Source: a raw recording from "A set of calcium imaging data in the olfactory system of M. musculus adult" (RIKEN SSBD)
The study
Two-photon GCaMP imaging of the living adult mouse olfactory system, from sensory neurons to mitral/tufted cells, comparing activity during nasal airflow (natural breathing, artificial sniffing or continuous flow) and during odors at several dilutions.

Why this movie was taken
It is one trial of a series pairing benzaldehyde or valeraldehyde (1:100) with periodic or continuous airflow; another trial has the same caption. Here the labels indicate benzaldehyde and continuous airflow instead of sniff pulses; the odor itself may be pulsed. The signal is from mitral/tufted cells, inferred to be dendrites in glomeruli; the GCaMP variant is not recorded. Both panels show the same 509 x 24 µm strip (0.66 µm per pixel). Top: gray fluorescence, fixed contrast, lightly smoothed. Bottom: dF/F against the mean of 47-52 s, blurred by 4 µm: black no change, red +30%, yellow +80%, white +150% or more, blue -25%, cyan -50%. 207 frames, 0.106 s apart, each the mean of 3 scans, cover 47.0-68.8 s of a 76 s recording. Stimulus times are not recorded; odor onset near 54 s is inferred from other sampled trials in the series. There is no motion or bleaching correction, and the detector offset is not subtracted. The narrow strip shows only a slice of the tissue.

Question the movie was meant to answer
Does mitral/tufted cell calcium change around odor presentation under continuous airflow, and if so where, when and in which direction?

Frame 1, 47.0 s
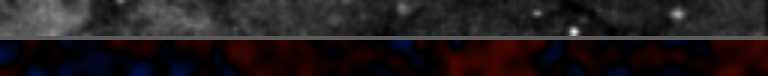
Mitral and tufted cells are the output neurons of the olfactory bulb. Each normally sends one apical dendrite into a single glomerulus, where its tuft receives glutamate from sensory axons sharing one odorant receptor, while periglomerular and short-axon cells inhibit or gate that input. Spikes and synaptic drive let calcium into the dendrites, and GCaMP reports it as brighter fluorescence; a fall below baseline would suggest that inhibition has cut tonic firing. Sniffing normally delivers odor in pulses, and airflow alone can drive some sensory neurons mechanically. Continuous flow removes the sniff rhythm, so this trial asks whether benzaldehyde still excites or suppresses these cells.

The cells are now in their pre-odor state, presumably with air already flowing. Diffuse fluorescence, strongest at one end of the strip, probably comes from dendritic tufts packed into glomerular neuropil, and the darker gaps may be glomerular borders or vessels. The few compact bright spots toward the other end could be dendrites cut in cross-section, small cell bodies or autofluorescent granules. Calcium sits near its baseline mean, with only weak patches above and below it. One frame cannot separate ongoing spontaneous activity from detector noise or slight tissue movement, and no glomerulus-sized response stands out.

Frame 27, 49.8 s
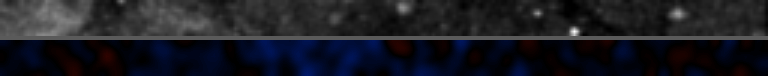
The mitral and tufted cells remain at baseline: over these 2.8 s no glomerulus settles into a higher or lower calcium level. Averaged over a whole territory, rises and dips stay within about 5%, and they swap places from one moment to the next. The mid-strip neuropil, for instance, goes from slightly above its mean to below it, briefly back above near 49.2 s and below again now, so the present dip is not sustained inhibition.

Some patches span tens of micrometres, broader than the smoothing, so part of this flicker could be shared subthreshold drive or irregular firing among tufts of one glomerulus. Different territories flicker largely independently, which argues against breathing or airflow moving or driving the whole strip together; photon noise weighs most in the dim tissue. The compact bright spots hold their position and show no clear transients. This flicker sets the bar: an odor response must be stronger, last longer, or stay tied to one glomerulus.

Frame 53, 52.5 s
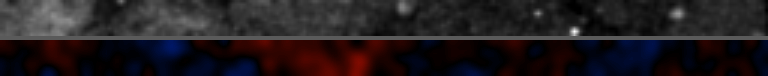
The mitral and tufted cells still show no sustained response, but the mid-strip neuropil has just produced the strongest coherent rise so far. It wavered within a few percent of its mean from about 50.2 to 51.6 s, slipped slightly below at 52.1 s, and now sits above baseline across most of one glomerulus-sized territory. The rise is small, about +7% on average and at most about +15% in its brightest patch. Tufts sharing that glomerulus may have fired together, spontaneously or driven by the airflow, but a swing this size barely clears the earlier flicker.

The rise precedes the inferred odor onset near 54 s, so it should not be called a benzaldehyde response unless that estimate is late. A brief shift in depth could mimic it, although the other territories do not move with it and the compact spots stay in place. Persistence in the mid-strip neuropil would be the telling sign.

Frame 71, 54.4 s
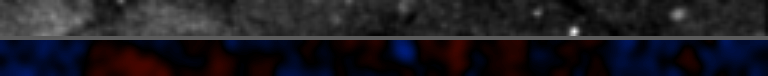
The mitral and tufted cells still show no clear odor response as the inferred benzaldehyde onset near 54 s passes. The mid-strip rise did outlast a single moment: it reached about +8% at 52.6 s, faded by 53.0 s, returned at about +7% between 53.6 and 53.8 s and was gone again by 54.1 s. Recurrence in one territory makes random photon noise less likely. Tufts sharing a glomerulus may be firing in brief spontaneous or airflow-driven bursts, though the size stays close to the flicker elsewhere.

The bright neuropil at one end has stayed about 3-6% below its mean since about 53.5 s, while its neighbour swung from about -7% at 54.2 s to slightly above baseline now. Weak inhibition of tonic firing is possible, but the dip began before the inferred onset and is hardly larger than earlier flicker. One compact spot near mid-strip has just dimmed for a single moment while the brightest spots keep their intensity, so a general shift in depth is unlikely.

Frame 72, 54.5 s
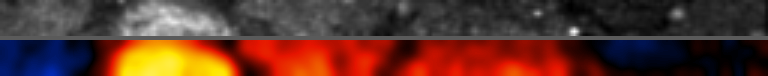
The mitral and tufted cells are now strongly excited, probably by benzaldehyde reaching the nose. Within about 0.1 s, dendritic tufts next to the end neuropil jump from near baseline to roughly +80-100% across about 80 µm, the size of one glomerulus. Its rounded edge now stands out even in raw fluorescence. Two neighbouring mid-strip territories rise together by about 20-45%, separated from it and from each other by weaker bands that are probably glomerular borders.

Such a sharp, shared onset fits synchronous sensory-axon glutamate release, probably amplified by external tufted cells, driving spikes into the tufts. All three are still on the rising edge, so the unequal levels may rank their latency rather than their sensitivity to the odor. The end neuropil dips to about -8%, barely beyond its level just beforehand, so new inhibition is not yet shown. The bright compact spots keep their positions, making tissue movement an unlikely cause. The timing fits the inferred onset near 54 s plus a short delivery delay.

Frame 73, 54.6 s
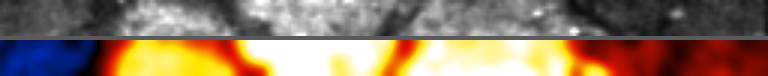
The mitral and tufted cells of the two mid-strip glomeruli surge within about 0.1 s, from roughly +20-30% to around or above +150%. The first glomerulus to respond barely rises further, reaching about +90%. It leads the other two by about 0.1 s yet ends up weaker: it may receive input sooner but reach its limit sooner, through depressing transmitter release or fast periglomerular inhibition, while the later two gather sensory drive and perhaps tuft-to-tuft excitation.

Dark oblique bands now separate the bright tufts in raw fluorescence too, supporting glomerular borders with input kept within each unit. A small patch just past the last border also lights up, probably the edge of another glomerulus. The far tissue rises by about 15%, which could be slight drive or out-of-focus light. The end neuropil deepens to about -12% as its neighbours peak, so lateral inhibition is possible but unproven.

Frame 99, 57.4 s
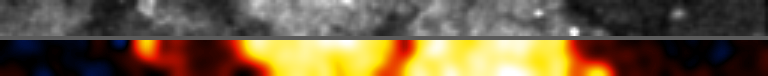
The mitral and tufted cells follow a regular 0.6 s rhythm, each glomerulus in its own way. Since 54.5 s the two mid-strip glomeruli have peaked near or above +150% five times, at about 54.8, 55.4, 56.0, 56.6 and 57.2 s, falling to about +50-75% between peaks. Nothing comparable preceded the odor, so resting breath alone is a poor explanation; odor arriving in pulses, with each pulse releasing a fresh volley from the sensory axons, fits best.

The first glomerulus joins every cycle and leads its neighbours by about 0.1 s, but its peaks shrink from about +90 to +50% and by 55.7 s it drops nearly to baseline between them. Transmitter depression, receptor adaptation or growing periglomerular inhibition could explain this. A compact structure at its edge instead ratchets upward as its troughs rise, probably a soma or dendrite that sums successive volleys.

The far tissue peaks near +40% on the first pulse and about half that or less later. The end neuropil falls to about -20% at onset, holds until about 55.5 s, then dips by 12-14% at each shared peak and returns to baseline between them. It is at baseline now only because this moment follows a peak. Such locking supports inhibition recruited by each volley.

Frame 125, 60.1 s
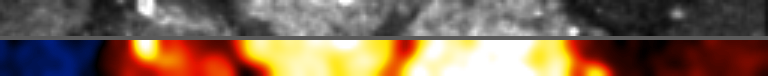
The mitral and tufted cells keep pulsing together every 0.6 s. The two mid-strip glomeruli climb to around +150% at about 57.8, 58.4, 59.0 and 59.6 s and are doing so again now. Between peaks the nearer one falls to about +45% while its partner stays near +80-90%, a rising floor that suggests calcium entry outlasting each volley there. Their peaks hardly weaken over the train. The first glomerulus also fires on every pulse, but only to about +40-50%, and it dips just below baseline in each gap. Its drive is weakened and gated pulse by pulse, not exhausted.

The end neuropil does the opposite, dipping by about 10% at each shared peak and now overshooting to about +10% in each gap. The pattern fits volley-locked suppression, perhaps through short-axon or periglomerular cells, followed by rebound or by recovery of tonic drive. A shared pulse could also time excitation and suppression separately.

The compact structure at the first glomerulus's edge keeps building, from about +50% in its troughs to +100%, while the surrounding tuft falls to baseline each time. It is probably a soma or dendrite with slower calcium clearance that sums across pulses.

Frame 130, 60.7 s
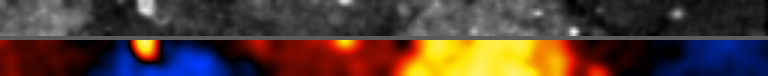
The mitral and tufted cells come down from their tenth pulse, each glomerulus on its own schedule. The first glomerulus, which led at odor onset, is already declining at 60.2 s while the nearer mid-strip glomerulus still climbs to about +145%. It crosses baseline by about 60.4 s and sinks to about -15 to -20%, past the -5% floor of its earlier gaps. The nearer mid-strip glomerulus then falls to about +20%, also below its usual floor near +45%, whereas its partner stops at about +75-85%.

The nearer glomerulus loses most of its signal with a time constant near 0.2 s, so the indicator follows falling calcium quickly. Fading calcium can explain a return to baseline, but the undershoot suggests that inhibition, or loss of tonic drive, cuts firing below its pre-odor level. The far tissue also dips, to about -10%. The end neuropil instead rises from about -10% to +10%, probably released from suppression, and stays up for several frames.

The compact structure beside the first glomerulus, and another at the nearer mid-strip one, stay high as their tufts fall, fitting slower calcium clearance or separate drive.

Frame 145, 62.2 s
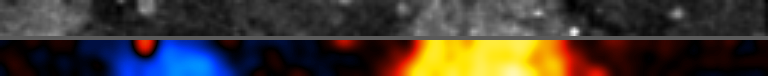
The mitral and tufted cells have stopped pulsing: no eleventh peak comes when one is due near 60.8 s, so the train of ten pulses, about 6 s, has probably ended with the odor. The glomeruli now settle into opposite, lasting states. The farther mid-strip glomerulus first falls with the last pulse to about +75%, then climbs back to almost +100% by 61.0 s and eases only to about +85%. The nearer one drops to baseline by 61.0 s and stays there. Rising calcium after the last pulse cannot be slow indicator decay, so calcium entry resumes or continues in its partner. Lingering odor, slow receptor deactivation or recurrent tuft excitation could supply it.

The first glomerulus deepens to about -30 to -35%, without rebounding. Such suppression fits persistent inhibition, or adapted sensory axons no longer providing tonic, perhaps airflow-driven, input.

The two compact structures fade smoothly, to about +30% and +15%, favouring slow calcium clearance over separate ongoing drive. The end neuropil and far tissue return close to baseline, so strong suppression is now local to one glomerulus of this strip.

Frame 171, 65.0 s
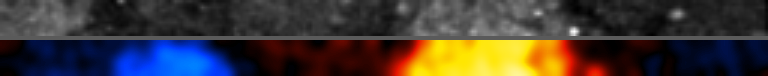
The mitral and tufted cells hold their opposite post-pulse states for another 2.8 s. The farther mid-strip glomerulus stays near +80%, dipping briefly to about +70% at 64.4 s, and eases slightly across its whole width. A patch toward its outer edge remains its weakest part, near +60%. The first glomerulus remains around -30 to -35% with no clear recovery. The nearer mid-strip glomerulus, end neuropil and far tissue only flicker around baseline.

The compact structure beside the first glomerulus provides an internal comparison: it fades smoothly to baseline by about 63.3 s, with a time constant near 1.5 s, as does the weaker one at the nearer mid-strip glomerulus. This fits calcium clearance after their drive has ended. A plateau outlasting that decay strengthens the case for continued calcium entry, probably from lingering receptor-neuron input or persistent tuft excitation.

The stable suppression likewise suggests a lasting block or loss of tonic input rather than brief feedback inhibition. A uniform change in airflow drive alone would not readily produce both signs, unless these glomeruli depend on it differently.

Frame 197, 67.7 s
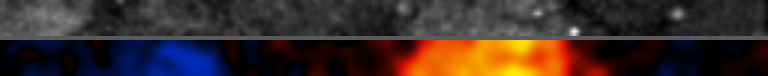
The mitral and tufted cells begin relaxing from both lasting states without reaching their pre-odor level. The first glomerulus recovers from about -30% to -15%, mostly between 65.9 and 66.8 s. This shows that its suppression wears off over seconds, and it argues against bleaching or permanent depth drift as the cause. Fading inhibition, or sensory axons regaining tonic release after adaptation, could explain it.

The farther mid-strip glomerulus eases from about +80% to +55%, with a brief partial rebound to almost +70% at 66.8 s. A narrow band within it stays brightest, but the band and its flanks fall by similar proportions, so the tufts probably share one waning drive at different strengths.

Both changes would fit clearance of lingering odor. A simple link in which the active glomerulus inhibits the first is less convincing, because suppression lifts even as that glomerulus briefly rebounds. The nearer mid-strip glomerulus, end neuropil and far tissue still flicker around baseline.

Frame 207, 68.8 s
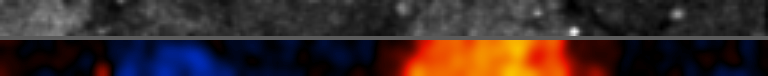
The mitral and tufted cells end the movie still displaced from rest in two glomeruli. The farther mid-strip glomerulus wavers around +53-62% until 68.3 s, then sits near +50%, so calcium entry is probably waning slowly. Its narrow band stays highest while a patch toward the outer edge sits near +40%, a stable pattern that suggests tufts of different cells within one glomerulus retain different drive or clearance.

The first glomerulus stays near -15%. It lifts to about -7% for a single moment at 68.3 s and is back near -14% by 68.6 s, so its recovery has slowed rather than continued steadily. Residual inhibition or still-reduced tonic sensory input could explain this. The other territories only flicker.

For this trial, then, mitral/tufted calcium changes sharply under the labelled continuous airflow, in both directions. Ten pulse-locked responses span about 6 s, and glomerulus-specific effects of both signs outlast the final pulse by over 8 s. The pulses probably track odor delivery, but stimulus times are not recorded and no odor-free trial is at hand, so benzaldehyde remains the probable rather than proven cause.

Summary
Mitral and tufted cells gather receptor-specific sensory input through dendritic tufts in glomeruli, where local inhibitory cells shape it. GCaMP reports the resulting calcium. From 47.0 to 54.4 s the cells stayed near baseline, with weak mid-strip rises of under 10%. At 54.5 s, probably as benzaldehyde arrived, one glomerulus jumped to about +80%; about 0.1 s later its two mid-strip neighbours surged to +150% or more. These glomeruli then fired ten pulses, one every 0.6 s until 60.2 s. The mid-strip pair kept strong peaks, while the first glomerulus shrank from about +90 to +40%. The end neuropil fell to about -20% at onset, then dipped 10-14% at each peak and recovered between them. When the pulses stopped the system split. The first glomerulus sank to about -30 to -35%, the nearer mid-strip one returned to baseline by 61.0 s, and the farther one climbed back to almost +100%. Both lasting states eased without resolving: at 68.8 s the farther glomerulus was near +50% and the first near -15%. Sustained calcium entry and prolonged inhibition, or loss of tonic input, are the likely causes.

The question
Largely answered for where, when and in which direction. Mitral/tufted calcium clearly changes under the labelled continuous airflow, in both directions and by glomerulus. The 54.4, 54.5 and 54.6 s frames show the abrupt onset; from then to 60.2 s the response repeats every 0.6 s; 62.2 s shows one glomerulus excited beside a suppressed one; 68.8 s shows both effects persisting. The repeat benzaldehyde trial reproduces the ten pulses, the end-neuropil dips and both after-effects. A valeraldehyde trial under the same airflow label instead strongly excites the end neuropil and far tissue and only weakly drives the mid-strip pair, so movement or airflow alone cannot explain the pattern. The rhythm is absent before and after the response here, unlike in the periodic-airflow trial, where the end neuropil oscillates throughout; this favours pulsed odor delivery over breathing. The cause is still inferred: stimulus times are unrecorded and there is no odor-free trial. Percentages are approximate because detector offset remains, peaks above +150% are clipped, and the strip samples only part of each glomerulus.

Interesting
1. The first glomerulus leads every pulse, weakens, then switches to suppression lasting at least 8 s. The repeat shows the same, but valeraldehyde, which excites it equally at first, leaves no such undershoot, so its own initial excitation is not sufficient. In the periodic-airflow benzaldehyde trial it is only briefly excited and then suppressed during the odor. Persistent inhibition or adapted sensory axons could explain this; basal glomerular activity depends partly on airflow-driven sensory firing (PMC13116878). I am confident of the reversal, unsure of the cause. Test: image sensory-axon calcium or glutamate alongside the tufts, then block GABA receptors locally.

2. The farther mid-strip glomerulus re-rises after the last pulse while its neighbour decays with a time constant near 0.2 s, so slow indicator decay cannot sustain it. Lingering odor or recurrent tuft excitation could. I am confident that calcium entry continues. Test: measure odor at the nose with a photoionization detector, vary pulse length, and compare axon and tuft signals.

3. The end neuropil is suppressed in step with every excitatory pulse and overshoots in the later gaps. Short-axon cells, which reach many glomeruli and release GABA (PMC7304284), are candidates; reduced sensory input is another. I am confident of the antiphase rhythm, less so of its circuit. Test: record valve timing and respiration, compare constant with pulsed odor, and silence short-axon cells.

